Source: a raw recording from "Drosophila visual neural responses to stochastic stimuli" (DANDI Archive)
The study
The authors alter ion channel expression in single cell types of the fly motion-detection circuit and ask how the timing of excitatory and inhibitory inputs bears on the speed tuning of direction-selective T4 (light edges) and T5 (dark edges) neurons.

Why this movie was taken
It is one of many recordings of T4/T5 activity in manipulated and control flies. By its label (T4T5_GC6f_Mi1) this is a genetic control: Mi1 driver, no manipulation. A living female Drosophila optic lobe is imaged by two-photon microscopy (930 nm); T4 and T5 express GCaMP6f, brighter as calcium rises. Left: fluorescence at one fixed contrast. Right: dF/F against each pixel's 25th percentile in this clip, black -34.3%, white +375.2%, dim pixels damped. The clip covers 0 to 59.69 s in 195 frames, each averaging 4 raw frames (about 0.31 s, assuming 13 Hz; the series header says 3 Hz, taken as an error), so fast changes are blurred. It is the first 780 of 11199 raw frames. Visual stimuli were used in the session, but what was shown here is not stored. Scale not recorded. Frames appear already motion-corrected, which can leave black margins and jumps; bleaching is uncorrected. Horizontal stripes or uniform flicker are probably stray stimulus light. The view may be rotated or mirrored.

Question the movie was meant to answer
Does T4/T5 calcium change during the session in this control fly, and if so where and when?

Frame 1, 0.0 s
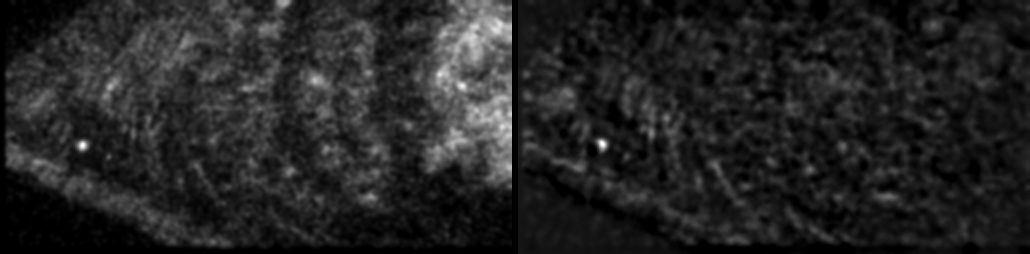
T4 and T5 neurons are the first strongly direction-selective cells of the fly's motion pathway. From other work, T4 dendrites collect light-edge signals in medulla layer 10 and T5 dendrites collect dark-edge signals in the first lobula layer (PMC6338461). Each dendrite compares offset excitatory and inhibitory inputs from neighbouring points in visual space, so motion in the preferred direction depolarises the cell and calcium enters. The axons of both types sort by preferred direction into four lobula plate layers (PMC5582866). Mi1 excites T4, and the study alters channels in such input cells to shift their timing. Here Mi1 carries only the driver, so the circuit should behave normally.

At the start the T4/T5 population appears close to rest. GCaMP6f gives dim, banded neuropil and, at one end, a brighter mass with dark round holes that look like unlabelled nuclei. That mass is probably the T4/T5 cell bodies, which other work places in the cortex just behind the lobula plate (PMC6338461), so the bands beside it are probably lobula plate layers. Its brightness may reflect expression as much as calcium. The dF/F panel shows no layer or column clearly active. Its one strong spot sits against a dark crescent, and the tissue margin has a similar light-dark pairing, so a small displacement of the brain explains these better than calcium entry.

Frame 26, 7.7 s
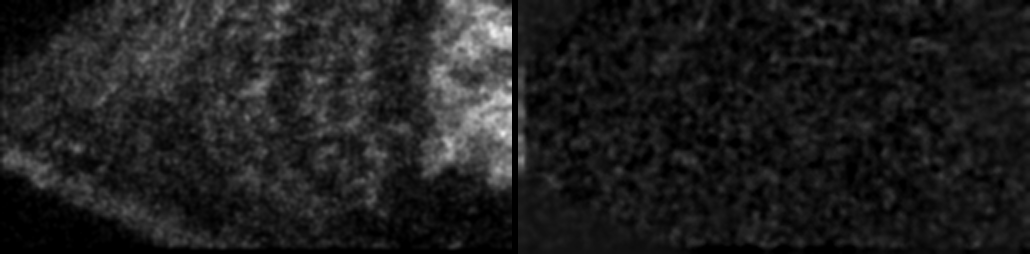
The T4/T5 population settles to rest and stays there. At 0.3 s nearly every labelled region stands slightly high, about 20 to 30% above rest in the bands and up to 60% in streaks nearer the margin, and all sink to baseline by roughly 3 to 4 s. This could be a fading calcium response to the start of scanning or to an earlier scene, or the brain settling towards its usual position. After that no layer or column of GCaMP6f-labelled neuropil brightens together. T4 and T5 are known to respond weakly to static or uniform scenes, so this quiet fits the absence of effective motion in their receptive fields. Brief or modest calcium rises could be lost in the averaging and wide dF/F scale.

The isolated spot fades in raw fluorescence too, over roughly six to seven seconds, so displacement alone, as I suggested earlier, doesn't explain it. GCaMP6f can report a calcium fall within about a second, so a single excitation ending is unlikely. More probably a compact bright structure drifted out of focus or bleached; a slow calcium decline in one process remains possible.

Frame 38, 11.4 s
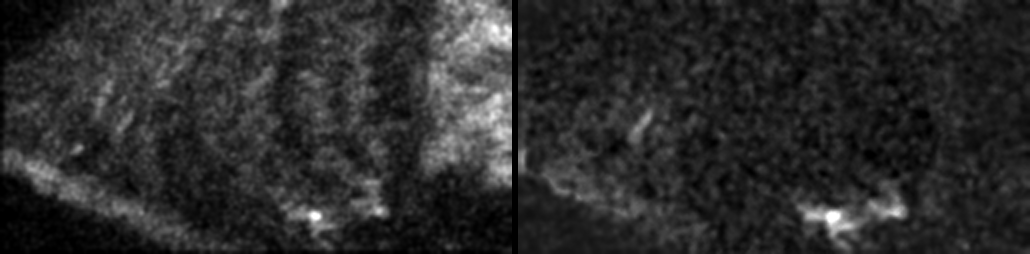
T4/T5 neurons leave rest: calcium rises in several places, first weakly and then strongly in one. From about 9 to 10 s GCaMP6f brightens faintly at the edge of the banded neuropil. By 10.2 s separate elongated streaks, perhaps individual axons or columns, and the band along the tissue margin join in, each 35 to 45% above rest. At 11.4 s a branched patch at the neuropil edge jumps, its core near the top of the dF/F scale. No matching dark flank appears and neighbouring structure is stable, so calcium entry fits better than displacement.

The empty space outside the tissue also brightens steadily from about 9.2 s. This is probably stray light from the stimulus screen, so the screen is getting lighter as the cells wake. The tissue rises well beyond that glow. A light edge moving across the eye would explain both, and T4 is the type known to respond to light edges (PMC7069908). The marginal band would then probably be medulla layer 10, where T4 dendrites lie, and the streaks T4 axons running to the lobula plate.

The active site shifts along the neuropil edge, and the streaks change between samples. T4 cells are retinotopic, so an edge moving through successive receptive fields could produce this.

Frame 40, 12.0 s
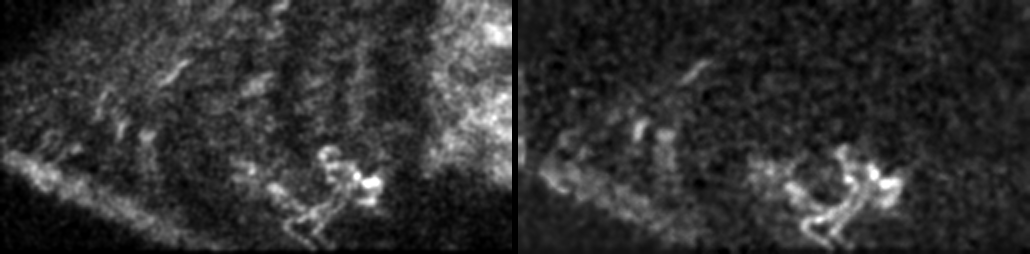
More T4/T5 processes are recruited, and calcium spreads from the edge of the banded neuropil further into it. At 11.7 s GCaMP6f fills two diverging arms with bright, bouton-like swellings. By 12.0 s the original core has thinned to slender fibres, the arm farther from the cell bodies has dimmed, and new swellings light up deeper between the arms. The cell-body mass and tissue margin stay in place, so calcium entering different cells explains this better than displacement.

The fibres with swellings look like T4/T5 axons and their terminals. Each axon is known to serve one lobula plate layer, so if these bands are layers, the separate arms probably mean that more than one direction subtype is active. The inward shift fits a retinotopic sweep, though unrelated processes firing in turn could look similar.

Farther away, individual streaks also change, perhaps axons linking dendrites to terminals. The marginal band climbs to about 80% above rest by 12.0 s, well beyond what stray light adds. With the screen apparently still brightening, this suits T4 dendrites in medulla layer 10 answering a light edge, though some T5 activity can't be excluded.

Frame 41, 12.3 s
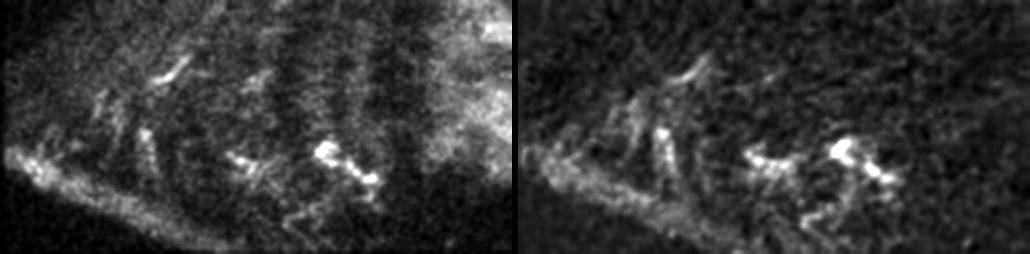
The wave of T4/T5 calcium moves deeper again, leaving the edge of the banded neuropil and concentrating in terminal-like swellings farther in. The slender fibres at the edge lose much of their GCaMP6f signal in one sample, while a swelling that was modest at 12.0 s becomes one of the strongest sites. A beaded chain still links it toward the cell bodies. The decline is quick but plausible for GCaMP6f once calcium entry stops, and residual signal in the fibres fits decay better than loss of focus.

The arm farther from the cell bodies, which had dimmed, now has a bright cluster slightly deeper in. Two groups with a quiet gap thus advance roughly in parallel, which strengthens the idea of a retinotopic sweep through two lobula plate layers, though layer identity is still a guess.

Nearer the tissue margin, two streaks strengthen and lengthen, so other T4/T5 processes, probably axons or dendritic branches, are being recruited as the edge fibres quieten.

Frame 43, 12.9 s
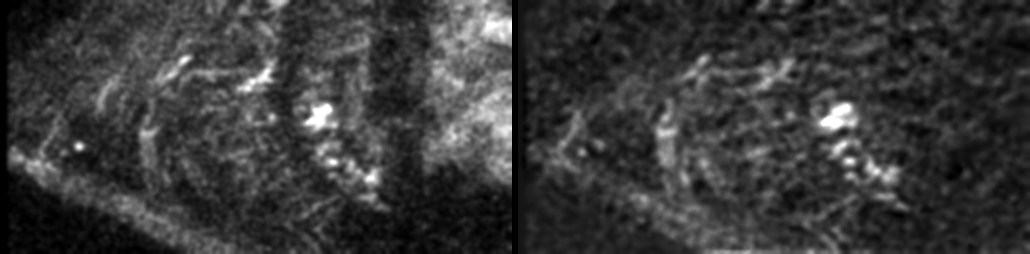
The calcium wave in T4/T5 keeps stepping along the arm nearer the cell bodies. At 12.6 s the leading terminal-like swelling weakens as a new one appears deeper; by 12.9 s GCaMP6f in that new site has become the strongest signal, leaving a trail of separate, fainter beads. Old and new sites coexist at 12.6 s, so successive terminals probably take turns, as a retinotopic sweep would predict.

The other arm instead loses most of its signal by 12.6 s and doesn't recover nearby, which weakens my earlier claim that the two groups advance in parallel. Its cells may have lost effective drive, or activity may have jumped deeper.

Meanwhile an oblique process deeper in the neuropil brightens, and by 12.9 s a thin fibre joins it to a streak nearer the margin, as an axon between dendrite and terminal might. A small focus shift could also help reveal this fibre, since a compact spot near the margin appears in raw fluorescence with little dF/F. The marginal band is fading.

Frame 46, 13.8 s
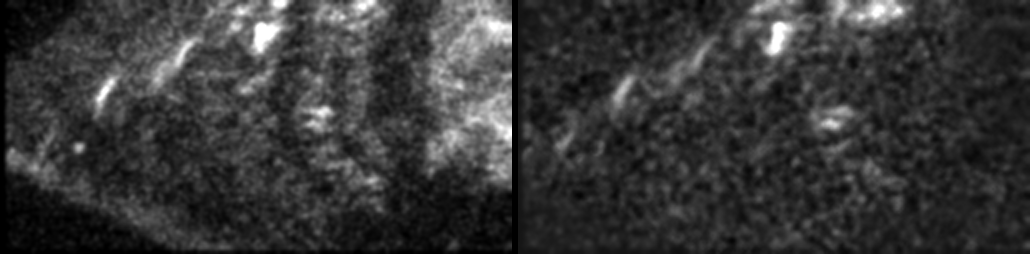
T4/T5 activity moves on to new sites deeper in the neuropil as the last group winds down. The terminal-like swelling that dominated at 12.9 s resolves into two lobes and fades in place over about 0.9 s, while the beads behind it sink toward background. That staggered decline fits GCaMP6f decay after calcium entry stops, earliest sites first.

A short process beyond the oblique one brightens weakly at 13.2 and 13.5 s, then jumps at 13.8 s as the oblique process and its connecting fibre fade. Another cluster flares beside it, nearer the cell bodies. Two separate bands are thus active again, so the farther arm's activity probably jumped deeper rather than losing its drive, which partly restores my parallel-sweep idea.

Toward the margin, the curved streak disappears while others farther along strengthen, and the marginal band is nearly back to rest. The streaks are probably axons of the same cells, so dendrites, axons and terminals may share one sweep. The centre of terminal activity has now crossed the imaged neuropil in a little under three seconds, as the stray light nears its plateau. That fits one light edge crossing the visual field, though the stimulus itself isn't stored.

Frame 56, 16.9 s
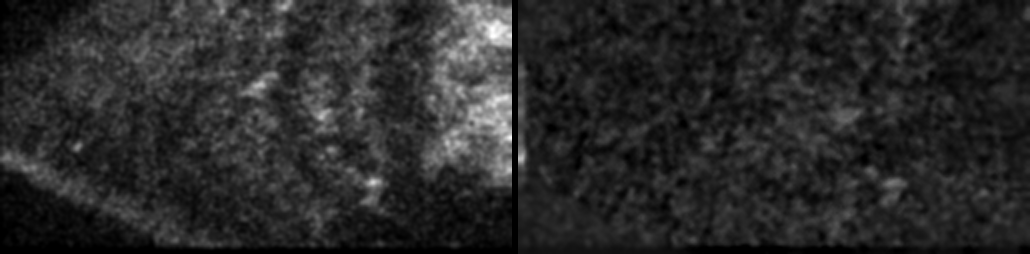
The T4/T5 response winds down and most of the population returns close to rest. The strongly active deep process and the streaks toward the margin have lost most of their GCaMP6f signal by 14.5 s, quick enough for decay after calcium entry stops. The last bright sites lie deeper still, at the border of the field, and dim by about 15.4 s. The stray light stays high after this, so the screen probably remains bright once the edge has passed. A steady bright scene would then drive these motion detectors only weakly.

The terminal-like swelling that led at 12.9 s doesn't fully recover. It stays about 70% above rest at 16.3 s, against roughly 200% at its peak, and is weaker by 16.9 s. Simple GCaMP6f decay, as I suggested earlier, doesn't explain that tail; slow calcium clearance or weak continuing drive might.

A small site near the original neuropil edge brightens faintly at 16.9 s, too weakly to call a new response. The cell bodies change little: they rise by about 9% around 13.5 s and are back at rest by 16.9 s.

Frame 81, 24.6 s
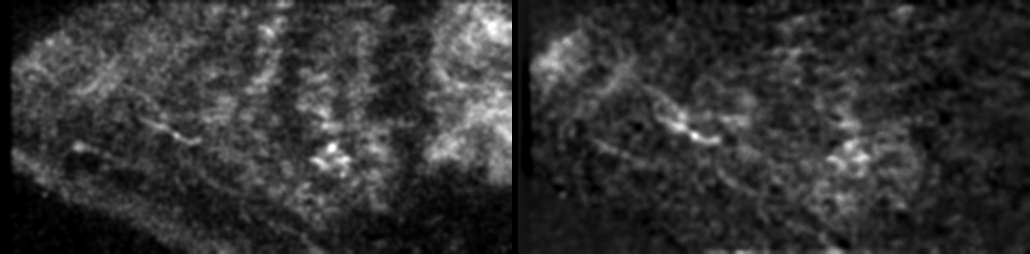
T4/T5 neurons rest, then enter a second bout of activity that involves different input regions. The faint site near the original neuropil edge grows by 18.2 s into a small patch with a thin process and is weak again by 19.4 s, so I was too cautious: it was probably a small, local calcium rise. The two-lobed site that lingered after the first bout also lifts briefly near 21.5 s. From about 20.6 s the stray light falls, so the screen is probably darkening.

By 23.4 s GCaMP6f brightens in beads at the neuropil edge, and by 24.6 s a cluster of terminal-like swellings deeper in has taken over. This order matches the first bout, so a second edge probably sweeps the retinotopic map the same way.

This time the marginal band stays at rest. Instead a diffuse patch brightens in the far corner, along the opposite tissue edge, and a branched process leads from it toward the terminals. A dark edge would drive T5, so the patch is probably the first lobula layer and the branched process T5 fibres. The brain is displaced slightly at 24.3 s and the focal plane differs at 24.0 s, but a shift doesn't easily light one dendritic region and leave the other unchanged.

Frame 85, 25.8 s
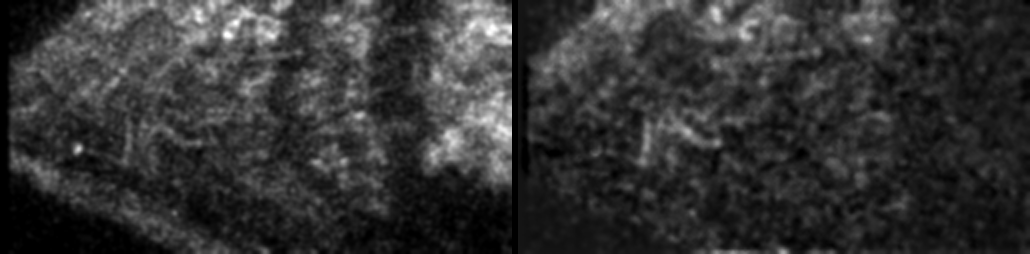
The second T4/T5 bout fades at its first sites while activity moves farther along the neuropil. The terminal-like cluster breaks into scattered, weaker swellings from 24.9 s and nears background in dF/F by 25.8 s, as expected when calcium entry stops. The bright process nearer the margin declines more slowly, and an upright fibre beside it peaks at 25.5 s, then dims.

The far-corner signal peaks at 25.2 s, almost three times its resting level, then spreads along the tissue edge toward the deep border. Meanwhile a looped cluster brightens at that border by 25.8 s, also in raw fluorescence. The patch's smooth texture suits a densely packed dendritic layer, and it travels the same way as the terminals, as matched retinotopic maps would predict. The marginal band, strong in the first bout, stays below about 25%. With the screen apparently darkening, T5 dendrites in the first lobula layer are the likeliest source.

The cell-body mass lies within a fraction of its usual position through these samples, so displacement can't account for the corner signal. Slight focus changes may still shape some fine fibres.

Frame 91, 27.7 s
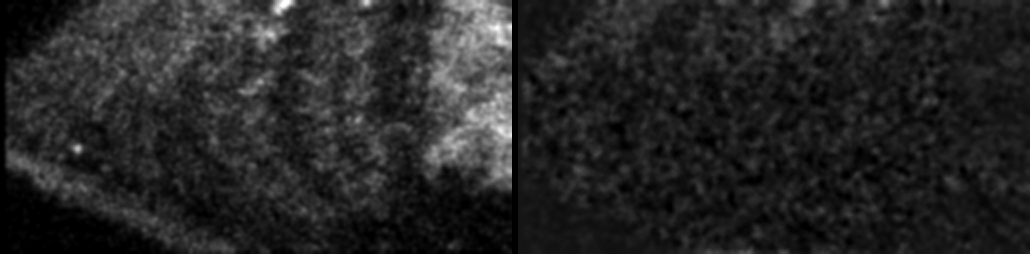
The second T4/T5 bout ends, and most terminals are back near rest by about 27.1 s. The upright fibre and the branched process beside it lose most of their GCaMP6f signal between 25.8 and 26.2 s, leaving only faint traces until about 26.8 s. The last activity stays deep. The looped cluster gives way to terminal-like swellings beside it at 26.2 s, then to a softer patch nearer the border at 26.5 s that weakens within two samples. The bout thus ends at the same deep border as the first, after crossing the neuropil in about the same time, just under three seconds.

The far-corner patch outlasts the terminals. It sinks steadily from about 125% above rest at 25.8 s to 44% at 27.1 s and 36% at 27.7 s. A smooth decline like this fits calcium leaving a dendritic layer better than structures slipping out of focus at one moment. A compact structure at the deep border also stays brighter than usual, which might be slow clearance or a small focus difference.

The stray light is now back at its low level, so the dark edge has probably finished its crossing.

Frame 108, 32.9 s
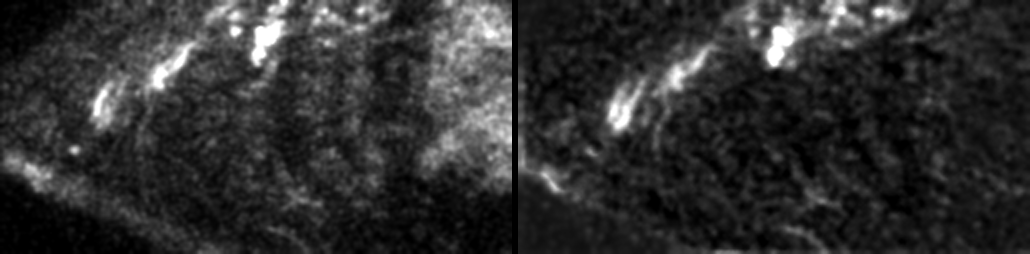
T4/T5 neurons rest for about four to five seconds, then enter a third bout that starts at the deep border of the field. Through 32.0 s GCaMP6f stays near baseline apart from a faint patch at that border at 28.6 s, gone by 29.5 s. At 32.3 s one terminal-like site on the border is already strong while the streaks toward the margin are only faint. By 32.6 s both are bright, and by 32.9 s swellings at the border are among the strongest sites, with smaller beads extending toward the cell bodies. The elongated streaks are probably axons.

The first two bouts ended at this border, whereas this one begins there. A sweep in the opposite direction across the retinotopic map would do this. The stray light starts climbing again from about 32.6 s, so the edge is probably light, and the streaks and marginal band of the first bout return while the far corner stays nearly quiet. T4 is thus the likelier source.

The compact spot near the margin barely moves, and raw fluorescence rises strongly, favouring calcium entry. Faint fibres near the original neuropil edge are less certain, because a slight focus change could reveal them.

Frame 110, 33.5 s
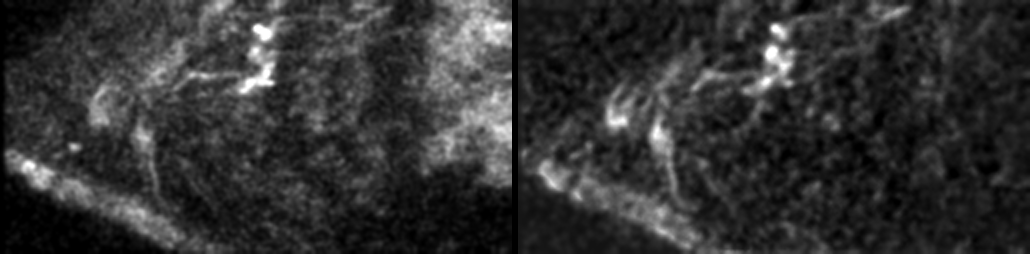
Activity in T4/T5 now steps away from the deep border, back toward the original neuropil edge. At 32.9 s the strongest terminal-like swellings lie near that border; by 33.2 s GCaMP6f reaches lower ones, and by 33.5 s an angled pair lower still is bright while the first sites shrink. The first bout travelled the other way, so this supports a reversed sweep across the retinotopic map. The beads nearer the cell bodies fade to thin fibres.

Toward the margin, the oblique streak fades as the upright fibre beside it brightens, so a similar handover probably occurs there. By 33.5 s a slender process runs from the angled terminals toward these streaks, as an axon from dendrite to terminal would.

The marginal band surges in step, from about 30% above rest at 32.9 s to 125% at 33.5 s, far more than stray light could add. The cell bodies hold position, so calcium in a dendritic layer is the best reading. Since the screen again seems to be brightening, this is probably T4 calcium in medulla layer 10.

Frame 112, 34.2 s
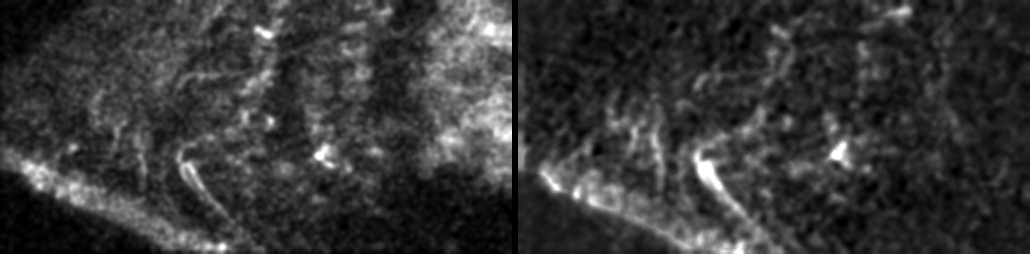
The reversed sweep of T4/T5 calcium continues toward the original neuropil edge and now involves a second band of terminals. By 33.8 s the angled pair has dimmed to slender fibres. A small cluster of terminal-like swellings meanwhile appears nearer the cell bodies, and by 34.2 s its strongest site lies closer to the neuropil edge. If the bands are lobula plate layers, at least two direction subtypes are probably active.

The same order holds toward the margin: the curved and upright processes fade as a pair of oblique processes farther along brightens over two samples. A fibre from the older terminal band curves toward this pair and by 34.2 s meets it in a sharp bend. This strengthens the idea that axons link matching points of two retinotopic maps, though continuity within one cell isn't proven.

The marginal band peaks at 33.8 s, nearly three times its resting level, and is still high at 34.2 s. That is its strongest signal so far and suits T4 dendrites passing a light edge. Its outline shifts a little, so slight movement may shape its margin but not a change this large.

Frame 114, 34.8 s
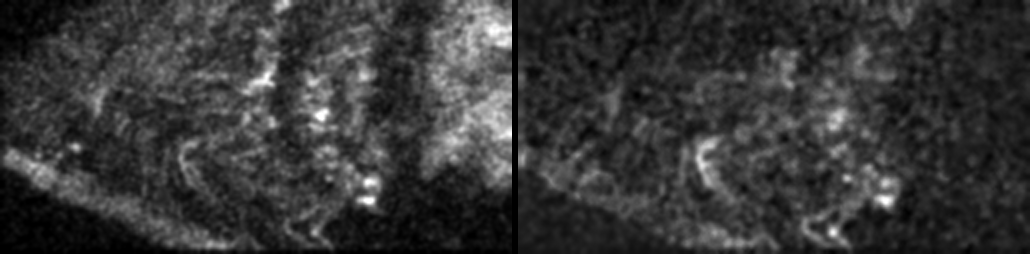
The reversed wave of T4/T5 calcium reaches the neuropil edge, close to where the first bout began. The terminal-like cluster that led at 34.2 s weakens by 34.5 s as looped processes light up nearer the edge. By 34.8 s a pair of swellings there, nearer the cell bodies, carries the strongest GCaMP6f signal, also bright in raw fluorescence. This handover completes a path roughly opposite to the first bout's, as a reversed retinotopic sweep would predict.

A beaded fibre runs from this edge group to a sharply bent process farther along, repeating the bend seen at 34.2 s. It probably represents the next axons linking inputs to terminals. The older oblique pair fades to a curved remnant, and the streaks near the margin nearly vanish, as expected once calcium entry stops. The marginal band sinks smoothly over the same samples, to about 65% above rest, so the dendrites are quietening as the last terminals fire.

The tissue looks smeared at 34.5 s, so brief movement may contribute to the looped shapes, but not easily to the sharp new swellings.

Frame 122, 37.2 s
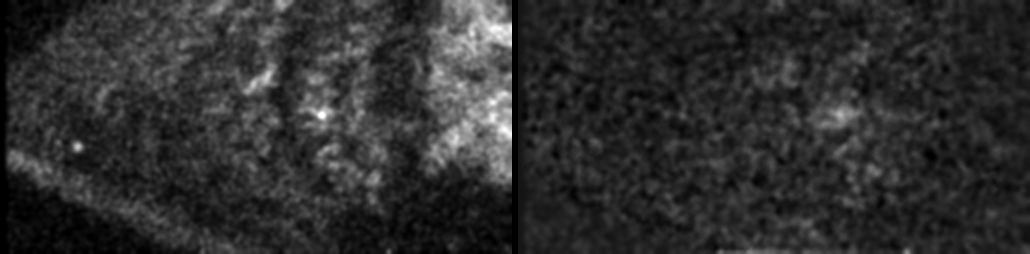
The third T4/T5 bout winds down after reaching the neuropil edge, and most regions are near rest by 37.2 s. The edge swellings are still bright at 35.1 s and much weaker by 35.7 s, while the sharply bent process beyond them loses its GCaMP6f signal within one sample. The edge has probably left the imaged part of the retinotopic map, since the stray light has risen to a plateau and stays there.

One two-lobed, terminal-like site, behind the wave front, does something different. It strengthens at 35.1 s, stays raised to about 36.3 s, then falls slowly and is still roughly half its peak at 37.2 s. A single passing sweep doesn't easily explain this. It is the same site that lingered after the first bout, again under an apparently bright screen. These terminals may receive prolonged drive or clear calcium slowly.

The curved process dims, partly returns at 35.7 s, then vanishes. The tissue margin shifts too, so movement probably contributes there and to the persistent strip at the field border.

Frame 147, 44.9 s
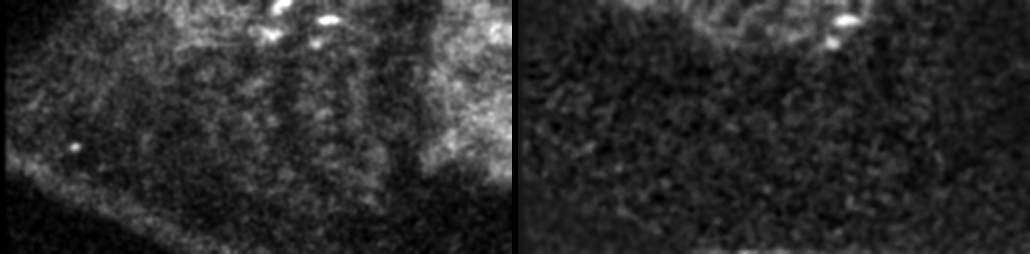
T4/T5 neurons rest for several seconds, then begin a fourth bout at the deep border of the field. The lingering two-lobed site fades into the background by about 39.7 s, so its calcium or drive did eventually clear. A faint patch at the original neuropil edge, with a thin process, is present from 39.7 to 42.5 s, clearest near 41.2 s, and gone by 43.7 s. It resembles the small rise near 18 s and is probably weak local activity.

By 44.9 s two terminal-like swellings at the deep border are strongly bright in GCaMP6f, with a broader, weaker patch beside them. Neighbouring structures in raw fluorescence brighten too, while the cell bodies and the compact spot near the margin hold position, so calcium entry fits better than displacement. Starting at this border matches the third bout, so another sweep toward the neuropil edge might follow, but direction can't be read yet. The broad patch could be many weakly driven processes or out-of-focus signal.

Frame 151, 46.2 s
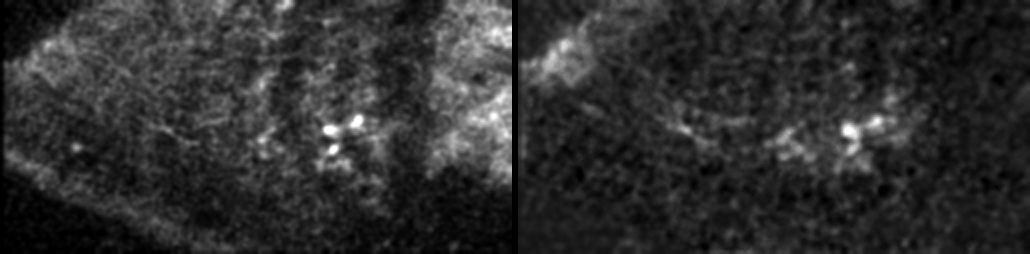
The fourth T4/T5 bout sweeps from the deep border toward the neuropil edge, as the third did. The border terminals stay bright to 45.5 s while an oblique process lights up closer to the edge. By 45.8 s new swellings appear farther on in both presumed lobula plate bands, and by 46.2 s the strongest cluster is there, mostly in the band nearer the cell bodies, with the border site nearly dark.

A diffuse patch travels in step. It brightens at the deep border at 45.2 s, then slides along the far tissue edge toward the corner, the reverse of its path in the second bout. A thin fibre leads from it toward the terminals at 45.8 s, and fibres farther along replace it by 46.2 s. This is what matched waves in a dendritic layer and its axon terminals would look like.

The marginal band stays at rest, as it did in the second bout, and the stray light is falling again. Both point to a dark edge driving T5, with the patch probably the first lobula layer. The light-edge bouts used the other dendritic band and different fibres, so T4 and T5 seem to take turns. The cell-body mass and compact spot hold position.

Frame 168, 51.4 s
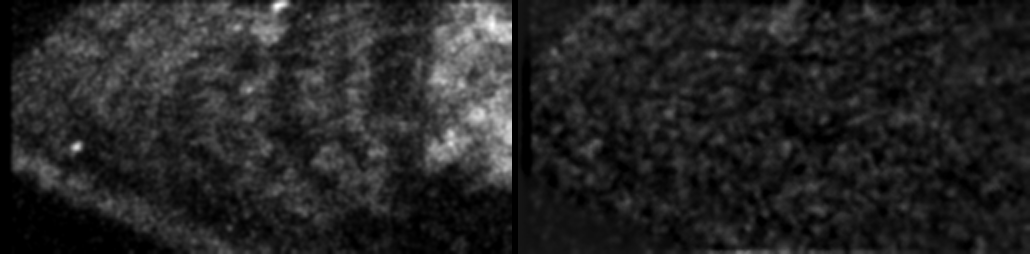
The fourth T4/T5 bout peaks, moves nearer the neuropil edge and dies out. The terminal-like cluster is strongest at 46.5 and 46.8 s, as compact swellings mostly in the band nearer the cell bodies. By 47.1 s it has become a broader, weaker group closer to the edge, which completes a path like the third bout's, though less of the outermost edge lights up. GCaMP6f there falls sharply by 48.0 s and leaves only faint traces at 48.6 s, as expected once calcium entry stops. The broad group could be more terminals driven less strongly, or decaying signal.

The far-corner patch fades more slowly. It holds near 60% above rest from 47.1 to 49.5 s, then declines to about 36% at 51.4 s. Terminals are near rest by about 49.5 s, so this presumed T5 dendritic layer is the last to quieten. The stray light reaches its low level near 48.3 s.

Late changes toward the margin are harder to trust. An upright fibre shows at 47.1 s, an oblique process at 48.6 s and a thin process beside the compact spot at 49.5 s. The spot itself dims and then returns by 51.4 s, and the tissue pattern is altered around 50 s, so focus shifts probably contribute, at least to the last of these.

